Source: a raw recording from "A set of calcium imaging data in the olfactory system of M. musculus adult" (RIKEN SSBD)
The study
In vivo two-photon GCaMP imaging of the adult mouse olfactory system, from sensory neurons to mitral/tufted cells, comparing activity during nasal airflow (natural breathing, artificial sniffing or continuous flow) and during odors at several dilutions.

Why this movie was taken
It is one trial of a series using acetophenone or guaiacol with periodic or continuous airflow. Here the labels indicate acetophenone 1:100 with periodic airflow, one artificial sniff per 0.6 s (inferred). The signal is thought to come from mitral/tufted cell dendrites in glomeruli (inferred); the GCaMP variant is not recorded. Both panels show the same 509 x 24 µm strip. Top: gray fluorescence, lightly smoothed. Bottom: dF/F against the mean of 47-52 s, blurred by 4 µm; black is no change, red +30%, yellow +80%, white +150% or more, blue -25%, cyan -50%. Frames are 0.106 s apart, each the mean of 3 scans, covering 47.0 to 68.8 s of a 76 s recording. Odor onset at about 54 s is inferred from sampled trials of the series, not recorded. There is no motion or bleaching correction, and the detector offset is not subtracted, so dF/F values are approximate.

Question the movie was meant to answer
Does fluorescence along the strip change with the odor or with the airflow pulses, and if so where, when and in which direction?

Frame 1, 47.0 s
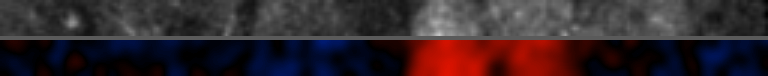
The strip crosses the glomerular layer of the olfactory bulb, where the axons of sensory neurons expressing the same odorant receptor converge on the apical dendrites of mitral and tufted cells. GCaMP, probably in those dendrites, brightens as calcium enters during synaptic excitation and spiking. Periglomerular and short-axon cells shape this output through inhibition within and between glomeruli. Air alone can also drive the pathway: in other work, many olfactory sensory neurons respond to mechanical stimulation as well as odorants, through the same cAMP signal (PMC7198493), so each inhalation can produce a calcium pulse. The experiment asks how acetophenone, expected near 54 s, alters activity already paced by artificial sniffs about every 0.6 s.

Before odor, one territory about 105 µm wide is already active, its calcium signal about 24% above its own pre-odor mean in one half and 17% in the other. A weaker seam divides it into these halves, each about 50 µm across. Mouse glomeruli have a median effective diameter near 78 µm (PMC12686850), so this may be two small or grazed neighbours, or one glomerulus with uneven dendritic packing. The flanking neuropil sits at or slightly below its mean, within what noise could give. This restricted elevation is probably an airflow-driven or spontaneous transient; one frame cannot show whether it follows the sniff cycle.

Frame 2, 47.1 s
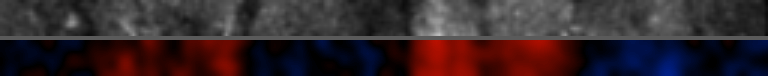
A second glomerular territory, on the other side of a quiet gap from the first, now switches on, with its calcium signal rising from slightly below its mean to roughly 10% above it within about 0.1 s. A rise this quick across about 100 µm of neuropil suggests synchronous excitation of many dendrites sharing one input, probably a volley from sensory axons with spiking and calcium entry in the mitral/tufted tufts. The intervening neuropil stays near or below its mean, which argues against a whole-field brightness change.

The first territory remains elevated but has weakened slightly, as expected if calcium entry has slowed while calcium clearance and GCaMP unbinding lag. The two territories may therefore be driven at different phases of one airflow pulse; in other work, glomeruli differ in sniff latency through receptor sensitivity and local inhibition. Unrelated spontaneous activity remains possible until the sequence repeats near 0.6 s. The neuropil beyond the first territory dips a little, too weakly to claim inhibition.

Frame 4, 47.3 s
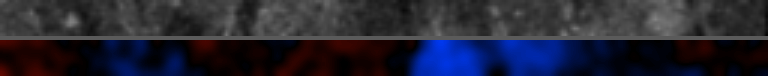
The first territory's dendrites shut down quickly: their calcium signal falls from about 15% above the mean to near or just below it in 0.1 s, then to 15-20% below it by 47.3 s. The mean includes earlier peaks, so this undershoot is probably the trough of a rhythm, with excitation paused and calcium cleared between air pulses. Local periglomerular inhibition could deepen it, but the movie cannot separate the two. Small puncta in the same territory hold their position and brightness, so sideways tissue motion is an unlikely cause. The two halves fall together on either side of a seam that changes less, which suits two co-driven glomeruli or one with a poorly responding core.

The second territory fades more gradually. Its edge nearest the gap is still raised at 47.2 s, while much of the territory is slightly below its mean at 47.3 s. This lag supports different phases. The gap's neuropil rises weakly, by about 4%, as both decline, perhaps a later, smaller response.

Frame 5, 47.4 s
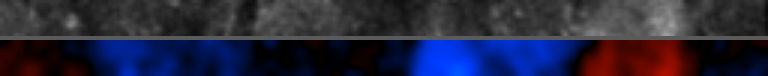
A third glomerulus, immediately beyond the first territory, now switches on while its neighbour is still silent. Within 0.1 s its calcium signal goes from near its mean to about 11-14% above it across roughly 70 µm, and the raw fluorescence brightens too. Its sharp borders and its rise beside a trough argue against a shared brightness change, and suit one receptor-specific sensory input exciting its tuft of mitral/tufted dendrites at its own phase. The small dip noted here at 47.1 s was probably the low point before this rise, rather than inhibition.

The first territory stays about 15-20% below its mean. Its seam falls too, but less, so the seam probably shares the same drive with a weaker swing, as a dendrite-poor border would. The second territory sinks further below its mean, as expected while calcium clears. The gap's faint rise has gone after two frames; because it covered the whole gap at once, a weak response at a late phase is as likely as noise. Three staggered peaks are consistent with glomerulus-specific sniff latencies, but no cycle has repeated yet.

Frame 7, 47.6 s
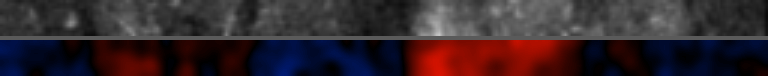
The first territory's dendrites fire up again, completing what looks like one airflow cycle: their calcium signal climbs from about 20% below the mean to roughly 10% above it by 47.5 s, then to about 20% above it, close to the level seen 0.6 s earlier. That interval matches the inferred sniff period, so sensory input driven by air pulses is now likelier than spontaneous activity, although one repeat cannot prove pacing. The seam rises with both halves, again by less.

The third glomerulus fades to near its mean as the first territory rises, and the second territory begins a new, weaker rise about 0.1 s after the first, repeating their earlier order. Fixed delays like these probably reflect receptor sensitivity and local inhibition.

The gap's neuropil sits about 5% below its mean at both 47.5 and 47.6 s, after its weak rise near 47.2-47.3 s. A swing in this direction suits a faint, late-phase response of its own, but it is small and has been seen only once.

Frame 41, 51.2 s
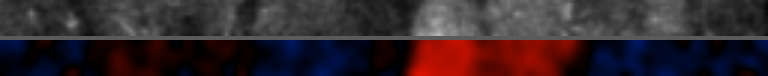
The glomeruli keep repeating the same staggered sequence at the sniff period, so sensory drive paced by the airflow pulses is now much the likeliest explanation for this pre-odor activity. The first territory's dendrites peak at about 16-22% above the mean at 47.6, 50.6 and 51.2 s, all multiples of 0.6 s apart, with no clear adaptation or build-up. Their calcium drains over about 0.3 s, then jumps from roughly 20% below the mean to 10% above it in 0.1 s, as expected if a synchronous volley drives entry and slower clearance follows.

The second territory again trails slightly, staying raised at 50.7 s as the first fades. The gap's neuropil peaks about 8% above its mean at 50.9 s, during the first territory's trough, and does so on every cycle, so it is probably a weak, late-phase glomerulus. The third glomerulus rises at 51.0 s, just before the first restarts, but only by about 5%, less than half its rise at 47.4 s; its receptors or synapses may be adapting to repeated air pulses. Stable latencies suit differing receptor sensitivity and local inhibition. The tissue does not shift sideways with the sniffs, though airflow-locked axial movement could still contribute.

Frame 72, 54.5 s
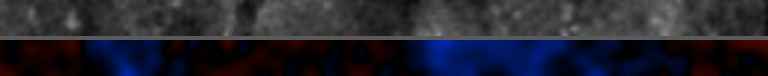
The glomeruli have followed the air pulses through to 54.4 s, and the first hint of acetophenone may be appearing now in the first territory. From 54.0 to 54.3 s its dendrites run a normal cycle, from about 20% below the mean to about 24% above in one half and 16% in the other, the same swing as before. At 54.5 s, however, the rhythm calls for a trough of 15-20% below the mean, and calcium stops falling at only 8-9% below. Both halves depart from the rhythm by far more than the usual cycle-to-cycle scatter, while the second territory, the gap and the glomerulus beyond the third show no clear departure from theirs. A little odor may therefore have reached these receptors first, although an early air pulse in this one input is possible.

Until then the pacing holds. The second territory follows about 0.1 s behind, and the seam fills less than the two halves beside it. The third glomerulus brightens only weakly at 54.1 s. Neuropil beyond it rises about 13% at 54.0 s, and rose about 20% at 53.4 s, so it is probably another airflow-paced glomerulus, with a slightly earlier phase.

Elsewhere the odor may still be travelling to the epithelium or passing through cAMP transduction, or the receptors may be insensitive to it.

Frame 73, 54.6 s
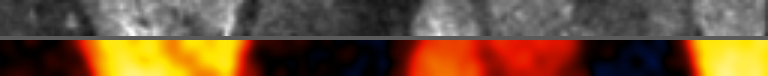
Acetophenone now appears to have reached the bulb: within one 0.1 s frame, mitral/tufted dendrites in selected glomeruli brighten far beyond their airflow-driven peaks. The second territory jumps from slightly below or near its mean to about 75-80% above it, and the glomerulus beyond the third reaches about 95%, with the raw fluorescence brightening too. The first territory climbs from about 10% below to about 40% above in one half and 27% in the other, where the 0.6 s rhythm still predicted a trough. This early, synchronous rise suggests that odorant-bound receptors recruited a strong sensory volley in all three, so none of them is insensitive to it.

The second territory no longer trails the first, so the odor has probably overridden the airflow latencies. The first territory's halves now differ in absolute strength across their seam, but by about the same ratio as in their air pulses, so the odor does not yet separate them into two glomeruli.

The gap and third glomerulus stay near or slightly below their means, ruling out a uniform brightness change. The third is also due an air pulse at this phase and misses it. Their receptors may bind acetophenone poorly, or lateral inhibition may be restraining them.

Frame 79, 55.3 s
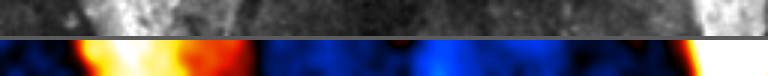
Acetophenone now splits the glomeruli into sustained responders and suppressed ones. The glomerulus beyond the third exceeds the 150% display limit from 54.7 s onward, so its true peak is hidden. The second territory divides: much of its outer part also passes 150% and averages near 115% by 55.3 s, whereas dendrites nearer the gap peak at about 80-100% and drop to roughly 35-45%. It is therefore probably two glomeruli with different odor affinity or adaptation, not one.

The first territory's excitation proves brief. Its calcium signal returns to near its mean by 54.8 s, when the old rhythm predicted a peak, then sinks steadily, to about 23% below it in the half nearest the gap and 15% in the other by 55.3 s, when another rise was due. The gap misses its late peak at 55.1 s and instead dips about 10% below its mean at 55.2-55.3 s, deeper than any of its air-only troughs. Because strong neighbours stay bright, lateral inhibition through short-axon and periglomerular cells is plausible, although in other work strong lateral inhibition came from only about 5% of surrounding glomeruli (PMC6367436). Reduced sensory input, including a direct block of these receptors by the odor, could also silence these dendrites.

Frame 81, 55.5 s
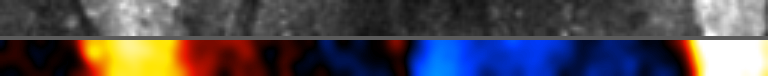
The odor responders are losing calcium while the suppressed glomeruli stay silent. In the second territory, dendrites in the outer part fall from above 100% to roughly 80-100% above the mean, and those nearer the gap from about 40% to 15-25%. Both fade smoothly, so firing has probably slackened through sensory adaptation, feedback inhibition or a pause between sniffs; a fresh rise would favor the pause. The glomerulus beyond the third stays beyond the display limit, with only its far margin starting to drop.

The first territory fails to rise in its due phase near 55.4 s, and its half nearest the gap sinks to about 30-35% below the mean at its core, so its suppression now outlasts a second cycle.

The gap's neuropil nearest the second territory recovers from about 10-15% below its mean to near or slightly above it by 55.4 s and holds. This comes 0.2-0.3 s before its old peak phase, perhaps a shifted volley or easing inhibition, though new puncta there also allow a slight focal shift.

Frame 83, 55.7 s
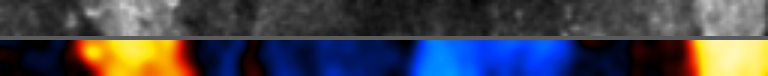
The odor responders keep losing calcium and no new rise refreshes them. The glomerulus beyond the third drops back inside the display limit, to about 110-120% above its mean. In the second territory, dendrites in the outer part ease to roughly 55-85%, while those nearer the gap fall from about 15-25% above their mean to slightly below it. The second territory's old peak phase, near 55.5 s, has passed without a rise, so a pause between sniffs explains the decline less well than sensory adaptation or feedback inhibition, although odor may have shifted the phase.

The first territory stays about 25-40% below its mean, so its suppression does not relax as its bright neighbours fade. Inhibition may outlast its drive, or sensory input may be missing.

The third glomerulus recovers from about 10% below to near its mean, close to its old early phase: perhaps weak airflow drive returning. The gap's recovery reverses to about 10% below, at its old peak time, so that recovery was only transient.

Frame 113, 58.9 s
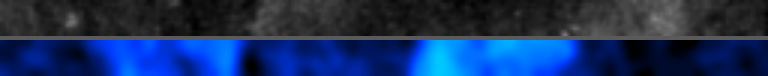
The second territory's odor response has turned into suppression. Its outer dendrites fall from about 70% above their mean through zero near 56.6 s to about 23% below, and the part nearer the gap settles at about 29% below. The glomerulus beyond the third drops from about 115% above to near or slightly below its mean, so strong drive alone does not predict a deep undershoot. Its decline is not smooth: small bumps near 56.7 and 57.4 s keep the sniff period, so air or odor pulses still excite these dendrites before they fall quiet.

The first territory sinks to about 32-40% below, deeper than its air-only troughs, and pulses by no more than 1-2%.

The gap's neuropil pulses on every sniff, from about 7% above its mean to 14% below, roughly twice its pre-odor swing. Its peak has moved about 0.1 s earlier in the cycle, and the tissue beyond the second territory peaks early too. Airflow drive therefore persists, and bleaching cannot explain such patchy loss. The deeper, earlier falls suggest that rhythmic inhibition, renewed by each odor pulse, cuts the air response short; in a repeat with continuous airflow, where the gap had no air pulses, it still dipped rhythmically after odor onset.

Adapted or blocked receptors, or lasting local inhibition, could silence the excited glomeruli; inhibition driven by bright neighbours now fits less well.

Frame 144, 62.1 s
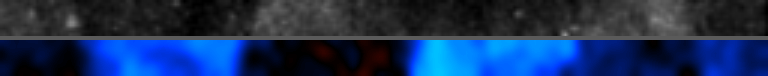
The odor's rhythmic effect appears to end during this stretch, but the silence it left does not. The gap's neuropil gives one last large, early pulse near 60.4 s, about 12% above its mean. Its pulses then shrink by more than half and return to their pre-odor phase, peaking about 6% above the mean at 61.7 s; tissue beyond the second territory slips back to its old phase too. The third glomerulus, held slightly below its mean until then, rises to about 15% at 60.6-60.7 s and again to 11% at 61.2-61.3 s, staying raised between the two. A simultaneous shift in separate glomeruli suggests that acetophenone stopped about 6 s after it arrived and that the third was released from inhibition. Repeat and guaiacol trials also change near 60.5 s.

Every glomerulus that acetophenone excited, even briefly, is now below its mean and without a clear air pulse. The first territory stays about 33-40% below and the second about 26-32%. The glomerulus beyond the third, near its mean at 58.9 s, has slipped to 10-13% below, so an undershoot does follow its strong drive, only later.

Airflow is still reaching the epithelium. In other work, odor and mechanical stimuli share the cAMP cascade in sensory neurons (PMC7198493), so adapted receptor cells could lose both responses. Long-lasting inhibition within each glomerulus remains possible.

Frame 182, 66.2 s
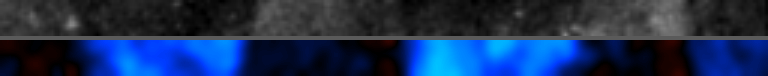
The odor-silenced glomeruli remain shut off while their unexcited neighbours pulse from a slowly rising baseline. The first territory's dendrites stay about 32-40% below their pre-odor mean, the second's about 26-31%, and the glomerulus beyond the third about 11% below, all flat through every sniff cycle more than 10 s after the odor volley.

Between them, the gap's neuropil peaks at about 9% above its mean at 65.9 s, then the third glomerulus at about 12-16% at 66.0 s, across its whole width. Tissue beyond the second territory reaches about 12%. Part of this gain is tonic: average calcium in all three has climbed by several percent since about 62 s, while the pulses themselves are only modestly larger and at or slightly above their pre-odor size. The same slow climb appears in a repeat with continuous airflow, so it does not depend on sniff pulses; easing inhibition could cause it.

The contrast favors silencing tied to each receptor's input. In other work, sensory neurons driven hard can fall silent through adaptation or sustained depolarization, losing air responses too (PMC7198493, most clearly in cells lacking olfactory marker protein). Persistent inhibition or adaptation within the bulb is also possible: mitral/tufted output can adapt while sensory input stays fairly stable (PMC8474650). If the odor ended near 60.5 s, the silence has already outlasted it by almost 6 s.

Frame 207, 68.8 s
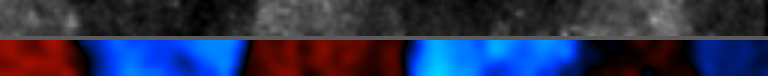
Acetophenone's imprint persists about 14 s after the odor volley: the glomeruli it excited stay silent, while their unexcited neighbours keep firing with each air pulse. The first territory's dendrites remain about 32-39% below their pre-odor mean, the second's about 26-31% and the glomerulus beyond the third about 11%, without a clear pulse or recovery.

Tissue beyond the second territory peaks at about 17% above its mean near 68.3 s, the gap at about 10% at 68.2-68.3 s, and the third glomerulus at about 16-22% at 68.4 s. All drain to near their means by 68.6 s, and the first two climb again by 68.8 s, one 0.6 s cycle on. The gap leads the third by about the same delay as before odor, so the phase advance seen while odor was present has left no trace in their latencies.

The gap's trough, about 5% below its mean before odor, now stays near it, and the whole baseline of these three areas sits 4-9% high. Weaker lateral inhibition from silenced neighbours could raise this floor, although slow focal drift might too. Sideways drift is too small to matter. Sharp borders between pulsing and silent glomeruli still favor loss of receptor-specific input, or inhibition confined within each glomerulus.

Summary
Each air pulse probably excites sensory axons, which drive calcium into mitral/tufted dendrites within receptor-specific glomeruli. From 47.0 to 54.5 s, these dendrites pulsed every 0.6 s in a stable, staggered order. The first territory swung from about 20% below to 16-24% above its mean.

Acetophenone probably touched the first territory at 54.5 s and reached the others by 54.6 s. The second territory and the glomerulus beyond the third surged, parts passing 150% by 54.7 s, while the first rose only briefly to 27-41%. The first was below its mean by 55.0 s; the second followed between 55.7 and 56.6 s and the glomerulus beyond the third by about 58 s. None recovered by 68.8 s. The gap, the third glomerulus and tissue beyond the second territory escaped excitation and went on pulsing. During odor their peaks came 0.1-0.2 s earlier, and the gap's swing doubled. Near 60.5 s, probably odor offset, these phases returned and the third glomerulus rebounded.

Odor therefore left two marks: a lasting, glomerulus-specific silence, and a reversible phase advance in unexcited neighbours. Sensory adaptation or depolarization block could explain the silence, as could persistent inhibition within glomeruli; rhythmic inhibition could explain the advance.

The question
Yes: fluorescence changes with both, and the movie answers most of the question clearly. Airflow-period pulses appear between 47.0 and 54.5 s, rising and falling in different glomeruli at different phases (compare 47.0, 47.3 and 47.6 s). The kymograph, through the second territory's part nearer the gap, shows pulses giving way to one odor response at about 54.6-55.5 s, then lasting suppression. The 54.6 s frame shows which glomeruli are excited, 58.9 s shows the switch in direction, and 68.8 s shows suppressed territories beside pulsing ones.

Attribution is partial: odor and airflow timing are inferred, and this trial lacks a no-odor control. A repeat reproduced the pattern. A guaiacol trial kept the first territory pulsing and shifted no phases, so bleaching or general decline is unlikely. Sideways drift is under one micrometre, but focal drift could distort small changes.

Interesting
1. *Silencing depth does not follow excitation strength.* The first territory, excited least, falls furthest (32-40%), while the strongest responder falls least (about 11%). With continuous airflow, and so no pulses to lose, the first territory fell only 14-19%. Loss of air drive may therefore account for about half the drop, and the rest lies below even the unpulsed baseline. The pattern is clear; the mechanism is uncertain. Imaging sensory terminals and dendrites together, with local GABA receptor block, would separate lost input from inhibition.

2. *Odor shifts the air-pulse timing of glomeruli it does not excite.* The gap's peak moves about 0.1 s earlier from 55.4 to 60.4 s, then returns. The repeat showed the same, and guaiacol did not. I am fairly confident of the shift. Odor-driven inhibition that trims the late part of each pulse could cause it, since continuous airflow revealed rhythmic dips there. Faster imaging with inhibition blocked could test this.

3. *Territories that pulse together separate under odor.* Parts of the second territory differ in odor amplitude and decay from 54.7 s, suggesting neighbouring glomeruli with different receptors. Guaiacol, which strongly drove only the outer part, makes this likely. Volume imaging with labelled axons and a dilution series would map the borders and affinities.

